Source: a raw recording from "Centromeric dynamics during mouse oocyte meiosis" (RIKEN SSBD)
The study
The collection holds confocal time-lapses of mouse oocytes in meiosis, covering SUMO, PIAS ligases, Sgo2 and PP2A at centromeres, and centromeric cohesion.

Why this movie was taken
It is one of several similar recordings of oocytes expressing mEGFP-PIAS1, a SUMO ligase; a parallel set expresses PIAS1(dn), its dominant-negative C350S form. It was not chosen for what it shows and may be uneventful. Left panel: fluorescence, green mEGFP-PIAS1 and magenta H2B-mCherry (chromosomes), a maximum projection of 10 planes 2.7 µm apart, so depth is lost and overlap of colours may be only apparent. Right panel: transmitted light, middle plane only. Field 30 µm, 0.094 µm per pixel; 105 frames about 9.46 min apart, 0 to 983.4 min. The meiotic stage at time 0 is not recorded, and no drug or stimulus is mentioned. Images are smoothed, gamma 0.8, with one fixed contrast per channel for this movie, so a weak channel can be mostly background. Bleaching is uncorrected. One frame is missing and black. Whole-field jumps are probably microscope re-centring.

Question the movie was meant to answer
Probably, where is the PIAS1 fusion relative to the chromosomes, and does this change over the recording?

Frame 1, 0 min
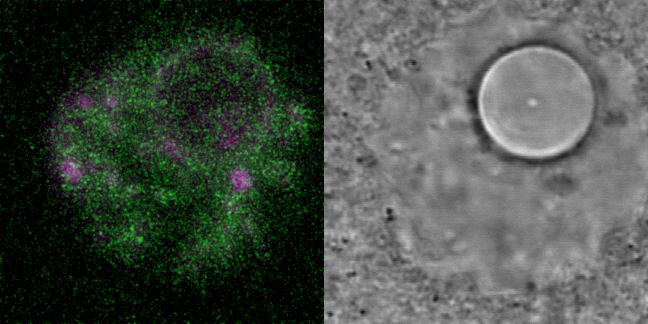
This is a mouse oocyte still in prophase I, with its germinal vesicle (nucleus) intact. In transmitted light the smooth nucleoplasm, roughly 25 µm across, excludes the granular cytoplasm and holds one large, round nucleolus about 10 µm wide. Oocytes are known to stay arrested here because cAMP and PKA keep CDK1 low. Once that brake lifts, CDK1 breaks down the envelope, the homologous pairs condense and attach to a spindle, and separase cuts arm cohesin at anaphase I, while Sgo2–PP2A protects cohesin at the centromeres.

H2B-mCherry marks chromatin in a few compact patches, probably heterochromatin such as clustered pericentromeres, with weaker signal through the nucleoplasm and a faint partial rim around the nucleolus. There are no individualized bivalents yet. A nearly complete chromatin ring would suggest a fully grown, transcriptionally silent oocyte, but this signal is too weak to decide.

PIAS1 helps attach SUMO to target proteins. Its mEGFP fusion is nuclear but patchy: it broadly follows the H2B-marked chromatin, leaves darker nucleoplasm between, and is reduced over the nucleolus. Sister oocytes expressing the C350S form fill the nucleoplasm far more evenly, so part of this PIAS1 is probably chromatin-associated, although overlap in a projection cannot prove binding. The brightest H2B patches are not its brightest spots. The movie can test whether PIAS1 disperses if the envelope breaks down, or stays on chromosomes or centromeres.

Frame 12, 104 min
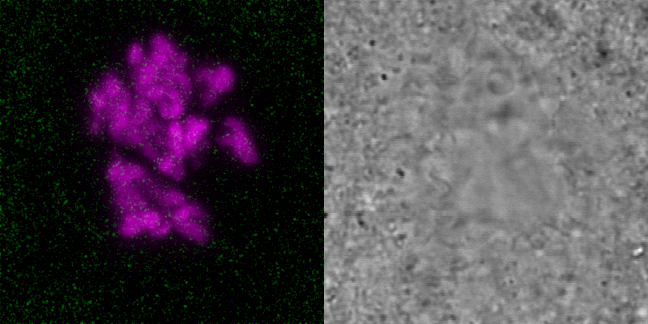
The oocyte has resumed meiosis: its germinal vesicle breaks down, probably because CDK1 became active. The nucleus stays intact through 76 min while its chromatin slowly gathers and H2B-mCherry brightens, drawing into lobes around the nucleolus by 66 min. By 85 min H2B-mCherry marks thick threads, the nucleolus has shrunk to about 8 µm and the nuclear outline has buckled. By 95 min only a 3 µm nucleolar remnant is left, and by 104 min it and the outline are gone and the chromosomes form a compact group of short, thick bodies, presumably condensing bivalents. Condensation concentrates H2B, but so abrupt a brightening may also reflect cytoplasmic H2B-mCherry loading once the envelope leaks.

mEGFP-PIAS1 becomes steadily more confined to chromatin, still tracing the lobes and nucleolar rim at 76 min while the nucleoplasm between them darkens. It then falls to background within a single interval, between 76 and 85 min, as the envelope gives way. The chromatin stays in view, so PIAS1 must leave chromatin as well as nucleoplasm. Release, perhaps driven by CDK1, and dilution into the much larger cytoplasm is likeliest, though degradation is possible. No centromeric enrichment is detectable, but a small bound pool could be hidden.

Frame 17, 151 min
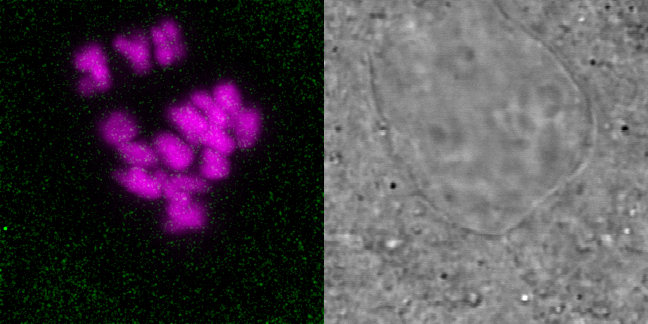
The oocyte finishes resolving its chromatin into individual chromosomes and enters early prometaphase I. H2B-mCherry marks fused lobes at 104 min, but by 113–123 min it shows separate, often curved bodies, which shorten and brighten into stubby, presumably bivalent chromosomes by 132–151 min. Condensin probably drives this compaction while chiasmata hold homologues together. The bivalents keep shifting, and by 151 min three lie apart from a tighter main group. Early microtubule forces may be moving them, but no metaphase plate has formed.

Around them a smooth, granule-free domain expands, from an ill-defined patch to roughly 20 µm across, with a sharp border from 123 min. This is probably the forming spindle's territory, bounded by ER or other membranes, since organelles gather around spindles in mouse oocytes. My earlier “outline gone” therefore needs care: persisting envelope remnants could contribute to this border, and tubulin is unlabelled.

mEGFP-PIAS1 remains near background, without detectable centromeric foci.

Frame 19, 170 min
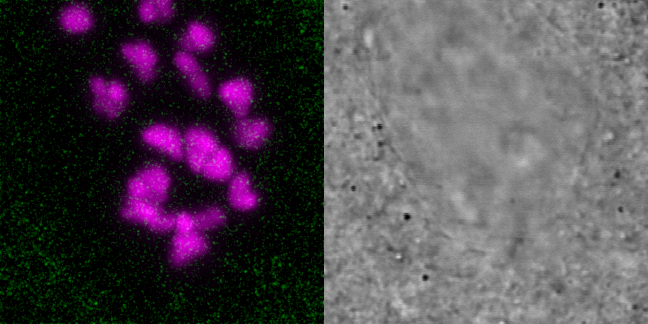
The oocyte is in prometaphase I, and its bivalents now spread apart instead of gathering toward a plate. The main chromosome group opens into two arms by 161 min. By 170 min most bivalents lie singly or in small groups around open spaces, across about 25 µm, with one at the field edge. In other mouse oocytes, growing microtubules and chromokinesins push bivalents to the surface of the young spindle, forming a belt before stable kinetochore attachment. That is probably starting here, though the projection hides depth and tubulin is unlabelled.

The border around the smooth domain breaks first near the lowest chromosomes, at 161 min, and is only faint traces by 170 min. A focus shift could contribute, but this piecemeal loss favours late envelope remnants dispersing over the lasting spindle boundary I proposed earlier. Losing that barrier may also free the bivalents to spread.

mEGFP-PIAS1 still forms no centromeric foci, and the sparse grain over chromosomes is too weak to show binding.

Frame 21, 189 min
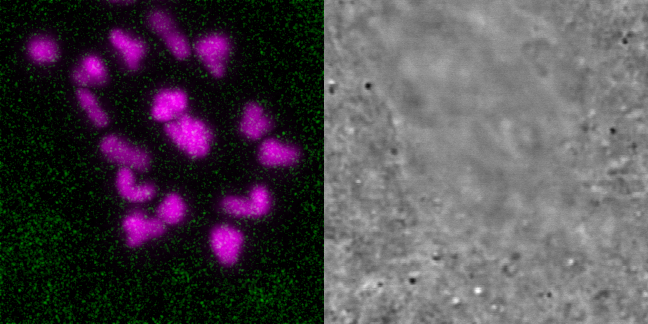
The oocyte's bivalents separate further in prometaphase I, and most now lie around the edge of a largely chromosome-free centre. The lower chain divides into left and right groups by 180 min, and these groups resolve into mostly single, bent or paired bodies by 189 min. This supports outward pushing by a growing microtubule mass, probably with chromokinesins. The two bivalents near the middle may lie on its upper or lower surface, a depth the projection hides. There is still no metaphase plate.

The smooth domain still excludes granules as its border fades, so something besides the envelope, perhaps the young spindle, may keep organelles out. Fine lines persist on its left side at 180 min, so I overstated the border's loss at 170 min.

The weak mEGFP-PIAS1-channel grain is denser in the cytoplasm than in this domain. That fits dispersal after breakdown, but autofluorescence could do the same. No centromeric foci are detectable.

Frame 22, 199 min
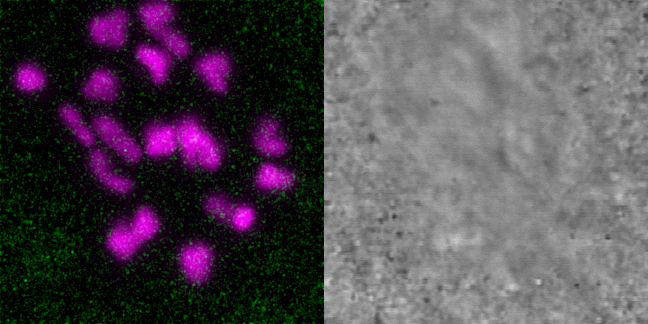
The oocyte remains in early prometaphase I, and its bivalents move relative to one another without gathering into a plate. Many share a drift of 1–2 µm, which oocyte movement or re-centring could explain. Beyond that, bivalents on opposite sides of the group shift in different directions, and the two central ones come to lie side by side. The motion partly resembles a turning of the whole group, but neighbours do not keep their spacing, so individual microtubule pushes or short-lived attachments probably contribute. Chromosome identities are uncertain over a 9 min gap, and some apparent movement may be tilt in depth.

The group still spans about 25 µm, with two bodies newly in view at its edge. The ring-like layout I described at 189 min is therefore loose, perhaps a tilted early belt. The granule-poor domain persists and shows faint streaks, but these cannot be identified as spindle fibres.

mEGFP-PIAS1 shows no reproducible centromeric foci; isolated specks over chromosomes resemble the surrounding noise.

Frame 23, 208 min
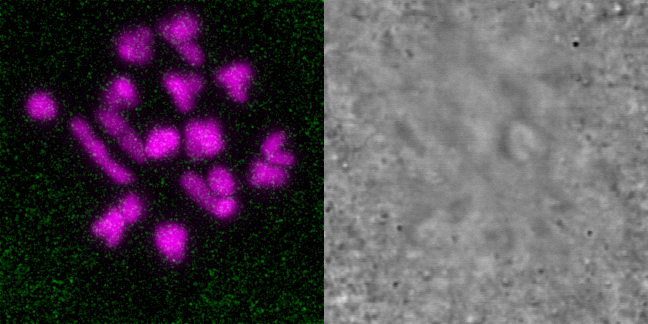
The oocyte remains in prometaphase I, but its bivalents now move more coherently and draw slightly inward. Upper bivalents travel about 2–3 µm one way while lower ones move a similar distance the opposite way, and the central pair barely moves. The group shortens along its longest diagonal from about 26 to 21 µm. This strengthens the turning I suggested at 199 min, though the outlying left bivalent does not fit a rigid rotation. Microtubules may be turning the young spindle and pulling in outer bivalents, but tilt in depth could also cause the shortening. There is still no plate.

The hinged left body straightens to about 7 µm, by stretching or by two bivalents aligning. The two-lobed central body rounds up as another appears beside it, probably overlapping bivalents separating.

In transmitted light, a ring coincides with the central bivalent, so some of the faint streaks I noted at 199 min may have been chromosomes.

mEGFP-PIAS1 still shows no centromeric foci; the brighter specks over chromosomes at 199 min do not recur.

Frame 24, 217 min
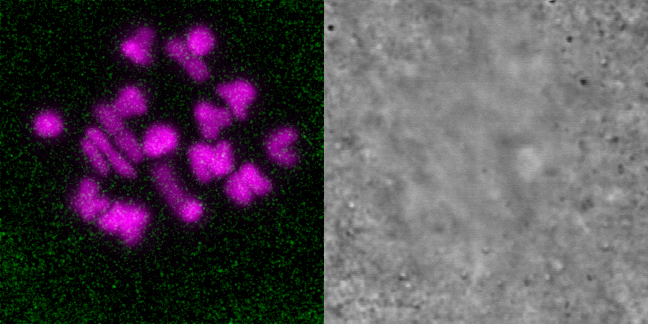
The oocyte's bivalents keep rearranging in prometaphase I, but only part of the group appears to turn. If I have matched bodies correctly, those above and to one side of the steady central bivalent shift 2–4 µm along the turn, while the lower ones move 3–5 µm the opposite way and crowd into a lower-left cluster. The opposite side moves much less, and its outlier goes against the turn. So the rigid spindle rotation I favoured at 208 min weakens; microtubules are probably carrying bivalents separately or in local groups, though tilt could contribute. There is no plate.

The long left body is replaced by two parallel rods, about 6 and 4 µm. This favours two aligned bivalents sliding past each other over one stretching, although one bivalent turning to reveal its two homologues is possible.

The bright transmitted-light patch shifts with its bivalent, supporting its identification as a chromosome. mEGFP-PIAS1 remains diffuse grain, without centromeric foci.

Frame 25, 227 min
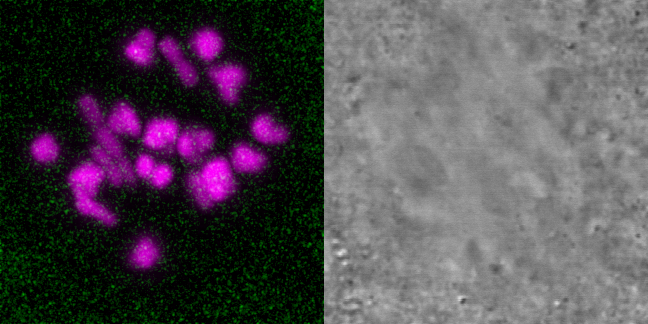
The oocyte remains in prometaphase I, and its bivalents keep changing neighbours without forming a plate. The central bivalent stays nearly still, while likely matches on one flank move about 2 µm upward and the opposite outlier moves about 2 µm downward. This runs against the earlier apparent turn, further weakening a sustained whole-spindle rotation. Local microtubule pushing and unstable attachments probably dominate, though tilt could contribute.

The lower-left cluster loosens, and one body now lies alone about 3–4 µm below its neighbours, so that crowding was temporary. The two parallel rods merge into a dim, overlapping group, leaving their sliding untested. Below the central bivalent, a long body gives way to two bright, touching lobes. This could be one bivalent tilting to show its two homologues, or different chromosomes; it is not evidence of segregation.

The transmitted-light patch again shifts with its bright chromosome, supporting that match. mEGFP-PIAS1 remains sparse grain, without distinguishable centromeric foci.

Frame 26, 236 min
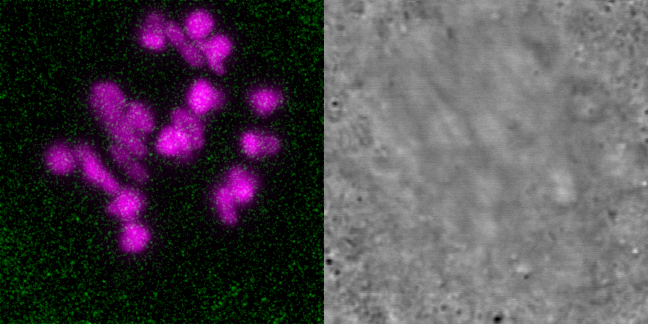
The oocyte is still in prometaphase I, and its bivalents regroup into clusters around new open spaces, without forming a plate. Most likely matches drift 1.5–3 µm upward, so part of this movement is shared. Against that drift, the large lower-right bivalent moves about 2 µm outward, and the left outlier moves inward to join a rod and two round bodies in a loose chain. Near the centre, one bright bivalent now lies 4–5 µm above a new overlapping cluster, and the separate two-lobed body is gone. Identities there are ambiguous, so I can no longer treat the central bivalent as a fixed reference. Local microtubule forces probably still dominate.

Several elongated bodies, in the left group, the chain and the upper cluster, lie along a similar diagonal. A common spindle axis may be starting to stretch bivalents, but this is tentative. Faint transmitted-light streaks beside the left group run the same way, and could be fibres or chromosome edges.

mEGFP-PIAS1 remains diffuse grain, without centromeric foci.

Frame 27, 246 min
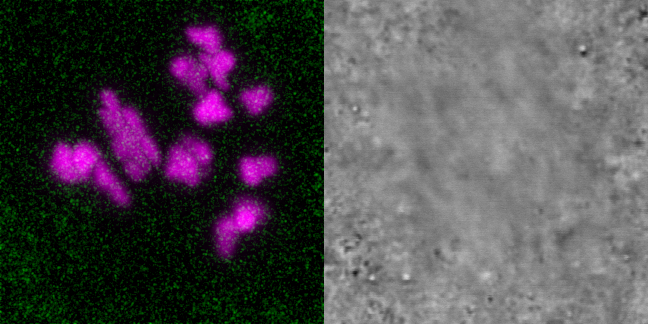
The oocyte remains in prometaphase I, but part of its bivalent set is now more ordered. The loose left group packs into a bundle about 9 µm long and 3 µm wide, with its bodies and a separate 5 µm rod beside it lying nearly parallel. This modestly strengthens the common axis I suggested at 236 min: microtubules may be pulling these bivalents along a forming spindle, before stable attachment. Projection overlap could exaggerate the bundling, and the lower-right two-part body slants the other way, so the order is local and there is no plate.

Most other likely matches shift about 1–2.5 µm downward, reversing the previous drift; oocyte movement or re-centring could explain this shared part. The two round bodies at the chain's lower end leave that place, while the left outlier becomes a touching pair. One may have moved there, but the other cannot be traced and could be hidden by overlap or outside the imaged depth.

mEGFP-PIAS1 remains diffuse grain, without centromeric foci.

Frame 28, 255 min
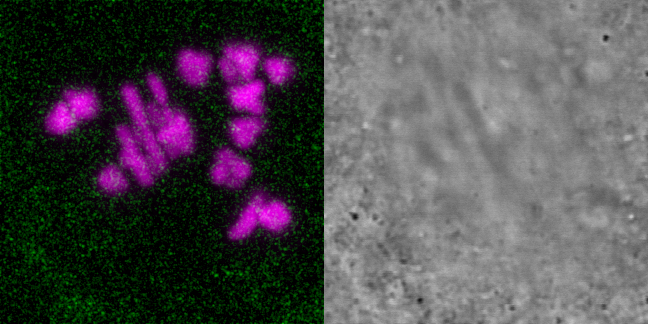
The oocyte is still in prometaphase I, and the bundle I described at 246 min opens into distinct, nearly parallel bivalents. One slender body about 8 µm long lies beside another of about 5–6 µm, with a short rod projecting from behind a bright round body. So the alignment was more than projection overlap. Microtubule tension is probably stretching some bivalents along a shared local axis, although the longest could be two bivalents end to end. They remain staggered, not yet a plate.

The touching left pair moves about 4–5 µm away from the adjacent rod, while a round body appears near the bundle's lower end; its origin is unclear. The other bivalents form a loose arc on the opposite flank and stay mostly rounded, so they are either less stretched or seen end-on. Attachment probably remains uneven.

Transmitted-light streaks largely follow the long rods, so chromosome edges probably explain much of them, though fibres may contribute. mEGFP-PIAS1 shows no convincing centromeric foci.

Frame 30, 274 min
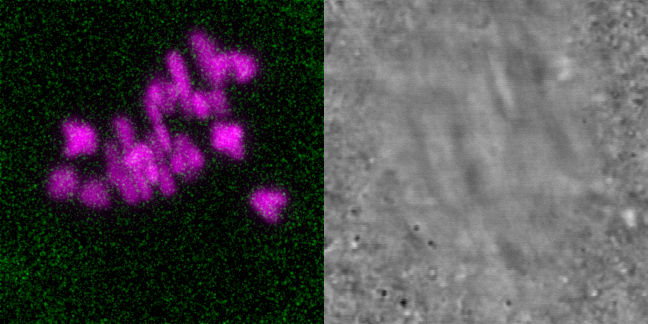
The oocyte's bivalents are gathering from their loose arc into a slanting band, probably the first rough step from prometaphase belt toward a metaphase plate. Until 265 min the parallel bundle and opposite arc largely persist, although the left pair separates and the lower-right two-part body comes apart. By 274 min much of the arc has closed in, forming a staggered band about 23 µm long with the bundle.

Several upper bivalents now appear elongated, and a slender body about 6 µm long lies between bundle and upper group. Most rods run steeply across the band, as expected if microtubules pull homologous centromeres toward opposite poles while chiasmata resist. This strengthens the common axis, so the order is no longer confined to the left bundle. Tilt could contribute, and rounded outliers suggest attachment is still uneven.

Some transmitted-light streaks match rods; others lie where no chromosome is visible and may be spindle fibres, though tubulin is unlabelled. mEGFP-PIAS1 still shows no distinguishable centromeric foci.

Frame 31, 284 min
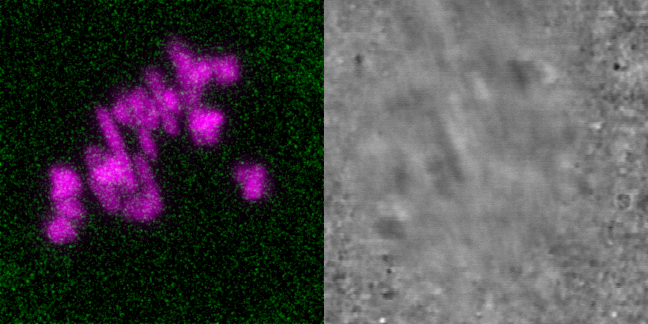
The oocyte's bivalents turn partly together as a rough band, but they have not tightened into a metaphase plate. Bivalents on the left flank move about 4 µm down, the lower-right outlier about 2 µm up, and the upper ones sideways. The band becomes roughly 10° steeper, and many rods tilt slightly the same way, so they still run steeply across it. That is what a reorienting spindle carrying attached bivalents would produce, and it supports the common axis, though oocyte rolling could do the same. The turn is not rigid: a broad body beside the bundle drops 5–6 µm, if matched correctly.

Local order changes too. The left outliers close into a chain, the bright right-hand bivalent draws about 1 µm closer to the upper group, and a slender rod now projects about 5 µm from the bundle, probably stretched between poles. The band remains about 23 µm long, so congression is incomplete. mEGFP-PIAS1 shows no distinguishable centromeric foci.

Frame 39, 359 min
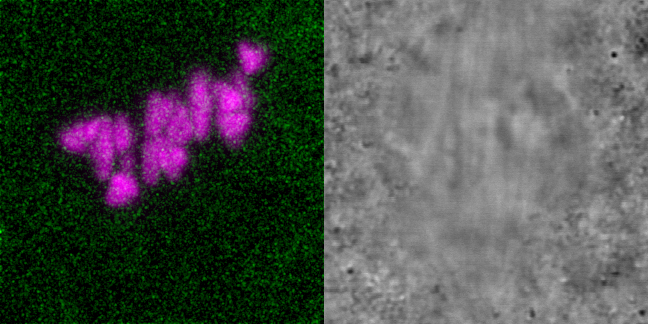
The oocyte's bivalents have moved closer to biorientation, and their loose band is becoming a rough, still unfinished metaphase plate. By 321 min most lie in a compact row of upright rods, some about 6–8 µm long, as if microtubules pull homologous centromeres toward opposite poles while chiasmata and arm cohesin resist. Congression is not steady: by 331 min round bodies project on both sides, and at 359 min one still lies off each end of the row. They may be incompletely attached or oscillating bivalents, although a few misaligned bivalents alone hold the mouse meiosis I checkpoint poorly (PMC3898714). The earlier lower-right outlier is last seen at 312 min; it may have joined the row or left the imaged depth. The row shortens from about 25 to 20 µm.

From 293 min, streaks parallel to the rods extend well beyond the chromosomes. They are probably spindle fibres, so chromosome edges, which I favoured at 255 min, cannot explain most of them now.

The mEGFP-PIAS1 signal is climbing slowly across the whole cell, probably as the fusion continues to be made. A faint excess is now measurable over the bivalents as a group, compared with the spindle area around them, without reproducible centromeric foci. PIAS1 may therefore be starting to reload onto chromosomes.

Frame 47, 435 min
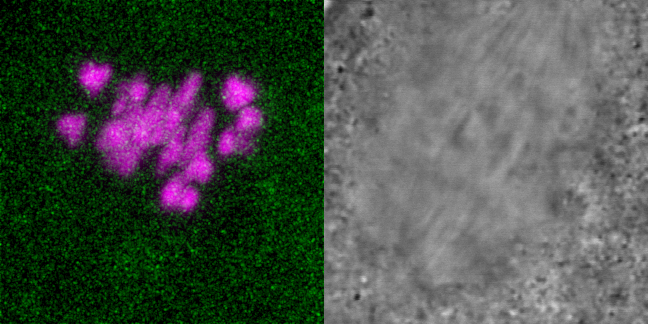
The oocyte is still in prometaphase I: its central bivalents stay stretched along the spindle axis, but peripheral ones have not stably joined a plate. Upright rods pack more closely by 407 min. By 426–435 min they lean roughly 25–30° the other way from their earlier slight tilt, and the transmitted-light fibres lean with them. The band turns too, now running from the upper-left bodies toward the lower two-lobed one. Fibres and chromosomes turning together suggests that bivalents are attached to a spindle that reorients, though whole-oocyte rolling remains possible.

Five or more rounded, bright bodies still surround the rods. A second body appears on the left by 416 min, from an unclear source, and the two-lobed body stays off the row. Weak tension, correction of wrong attachments or end-on views could explain them. So the steady gain in biorientation I implied at 359 min was too optimistic.

No homologues separate. mEGFP-PIAS1 keeps rising in the cell and is slightly brighter along the chromosome band than in the surrounding spindle, supporting weak association with whole chromosomes rather than centromeric foci. A separate faint haze recurs near the lower spindle end from about 397 min, too weak to interpret.

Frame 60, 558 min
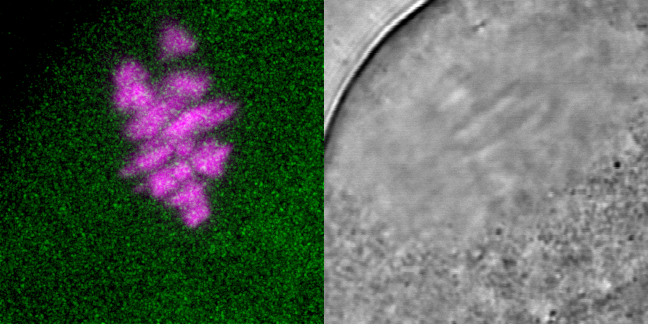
The oocyte gathers most outlying bivalents into its band, nearing but not reaching a metaphase plate. Congression is uneven: several rounded bodies flank both ends at 454–473 min, the right and lower ones join or abut the band by 520–539 min, and at 558 min only one is clearly detached. Microtubules and correction of attachments probably bring them in, though tilt could hide gaps. The band stays about 18 µm long and ragged. A gap at 520 min parallels the rods, so it separates neighbouring bivalents, not homologues; anaphase has not clearly begun.

Rods and fibres turn together by about another 40°, furthest at 501–511 min, then swing partly back. The oocyte surface comes into view, with the nearest bivalents roughly 6 µm away, so the spindle is peripheral and lies obliquely along the cortex. Re-centring prevents calling this migration.

mEGFP-PIAS1 now clearly accumulates over the chromosomes: by 558 min the band is about one and a half times as bright as the spindle area beside it, while the granular cytoplasm is brighter than that area but dimmer than the band. The haze I placed near the spindle end was probably this cytoplasm. The enrichment spreads along the bivalents, and no centromeric foci appear.

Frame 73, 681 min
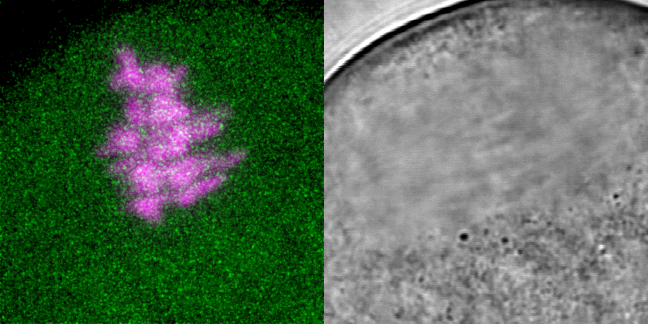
The oocyte packs its bivalents into a shorter but still ragged prometaphase band, without separating homologues. At 577 min the rods lie nearly parallel, with some rows up to about 9 µm long, perhaps two bodies end to end. The upper outlier closes in by 596–624 min, but at 624–643 min two rounded bodies stand apart on one pole-facing side. No matching set appears opposite and both abut the band by 662–681 min, so unstable attachment or tilt explains them better than early anaphase. Congression is therefore reversible, and I made 558 min sound too close to metaphase. The band shortens from about 18 to 16 µm, though slender ends still extend toward one pole.

Rods, fibres and the visible cortex all change angle, favouring some whole-oocyte rolling. The nearest chromosome is now about 4 µm from the cortex rather than 6; spindle movement or tilt could explain that.

mEGFP-PIAS1 keeps brightening across the cytoplasm, and faster on the chromosomes, where its excess over the neighbouring spindle area nearly doubles between 558 and 681 min. Continued synthesis probably supplies it, and chromosomes retain some. H2B-mCherry brightens little, so bleed-through cannot explain the gain. The signal coats the bivalents broadly rather than marking rod ends, so centromeric enrichment remains unsupported.

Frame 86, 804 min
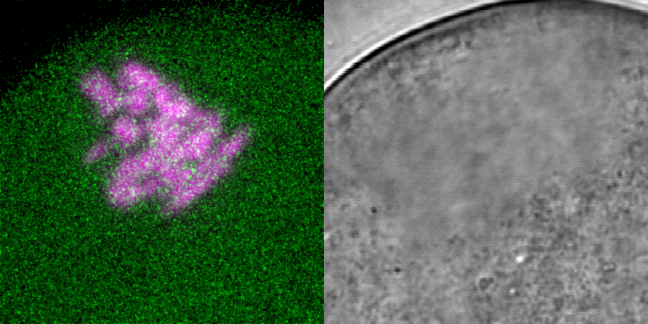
The oocyte stays in prometaphase I and its band loosens again, with no coordinated separation of homologues. One slender process extends from the band's lower end at 690–700 min and reaches about 9 µm toward one pole by 719–728 min, making its whole row 15–18 µm long. It then shortens, and the row is about 11 µm long by 785 min. Microtubules probably overstretched a bivalent, or pulled a misattached chromosome, until attachment or tension eased; two bodies end to end, or tilt, could also explain it. Shortening argues against this being anaphase.

On the opposite pole-facing side, a two-part body stands off by 756 min, and a small round body and thin rod lie partly free by 804 min. Some 12 h after breakdown began, unstable attachments may be keeping the checkpoint on, but a few misaligned bivalents usually do not suffice in mouse meiosis I (PMC3898714). Whether PIAS1 expression or imaging contributes needs controls.

Fibres blur in transmitted light at 785 and 804 min but are traceable between, so focus probably explains it and the spindle persists.

mEGFP-PIAS1 now coats the whole chromosome band at about 1.6 times the surrounding level. A brighter spot sits at one band edge at 785 min, but specks do not mark paired centromeres.

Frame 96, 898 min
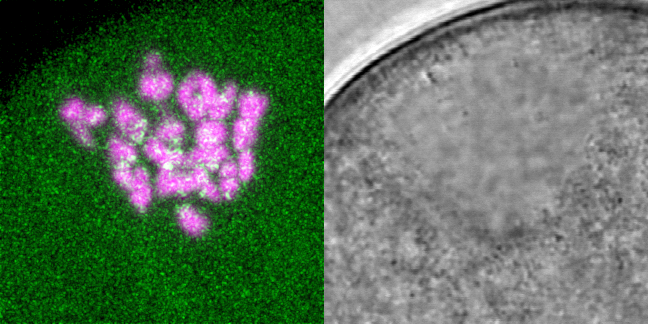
The oocyte's chromosome band turns until it is seen nearly end-on, and meiosis I shows no homologue separation. Fibres and parallel rods are still visible at 813 min. By 842 min they give way to separate, mostly shorter and rounder bodies, and total H2B-mCherry in the projection has risen by nearly half. That is what bivalents formerly stacked in depth would give when they come to lie side by side, with spindle fibres pointing along the line of sight. A few rods persist on one flank. By 842 min H2B-mCherry resolves one body as a ring 3–4 µm wide, still visible at 898 min. This fits a bivalent whose homologues are joined by two chiasmata, so its arm cohesion has probably not been lost.

Tilt may not be the whole story. One bivalent leaves the band by 832 min, trailing a thin process, then climbs about 5 µm along that flank, and another separates below by 889 min. Some alignment is probably lost as well, and the set spans about 19 by 16 µm at 898 min.

mEGFP-PIAS1 covers the chromosomes at about 1.7 times the surrounding level. From 823 min brighter specks also lie over or between them, far more often than in cytoplasm. They support a chromosome-associated pool, but do not consistently mark paired centromeres.

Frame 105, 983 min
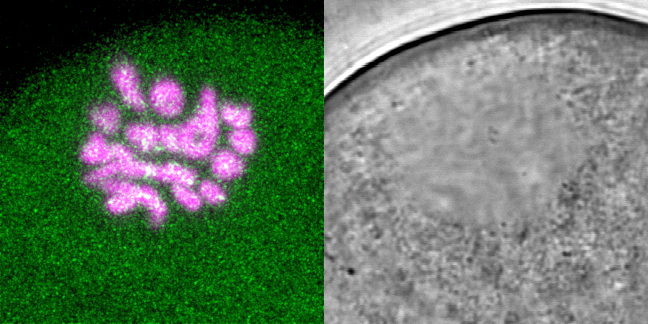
The oocyte ends the recording still in meiosis I, about 15 h after envelope breakdown, with no homologue separation or polar body in view. Two sister oocytes expressing the same fusion separated homologues about 7.5 and 9.5 h after breakdown, while a third also had not by the end. A lasting checkpoint or failed cohesin cleavage is possible, but PIAS1's role needs controls.

The bivalents draw into a roughly round field about 16 µm across, still changing neighbours. The left outlier moves up and stays apart, while the lower one rejoins the group by 983 min. Central bodies line up end to end, forming an 8–9 µm chain by 964 min. A bivalent ring is clear again at 946 min, suggesting chiasmata still hold. The disc is as wide as the band was long at 681 min, so it could well be a plate seen end-on, and the loss of alignment I called probable at 898 min is less certain.

mEGFP-PIAS1 still outlines whole chromosomes at about 1.7 times the surrounding level. Brighter specks recur among the central bodies from 908 min and, somewhat fewer, are still there at 983 min. This makes a chromosome-associated pool clear, but without a centromere marker or consistent pairing, centromeric binding remains unproven.

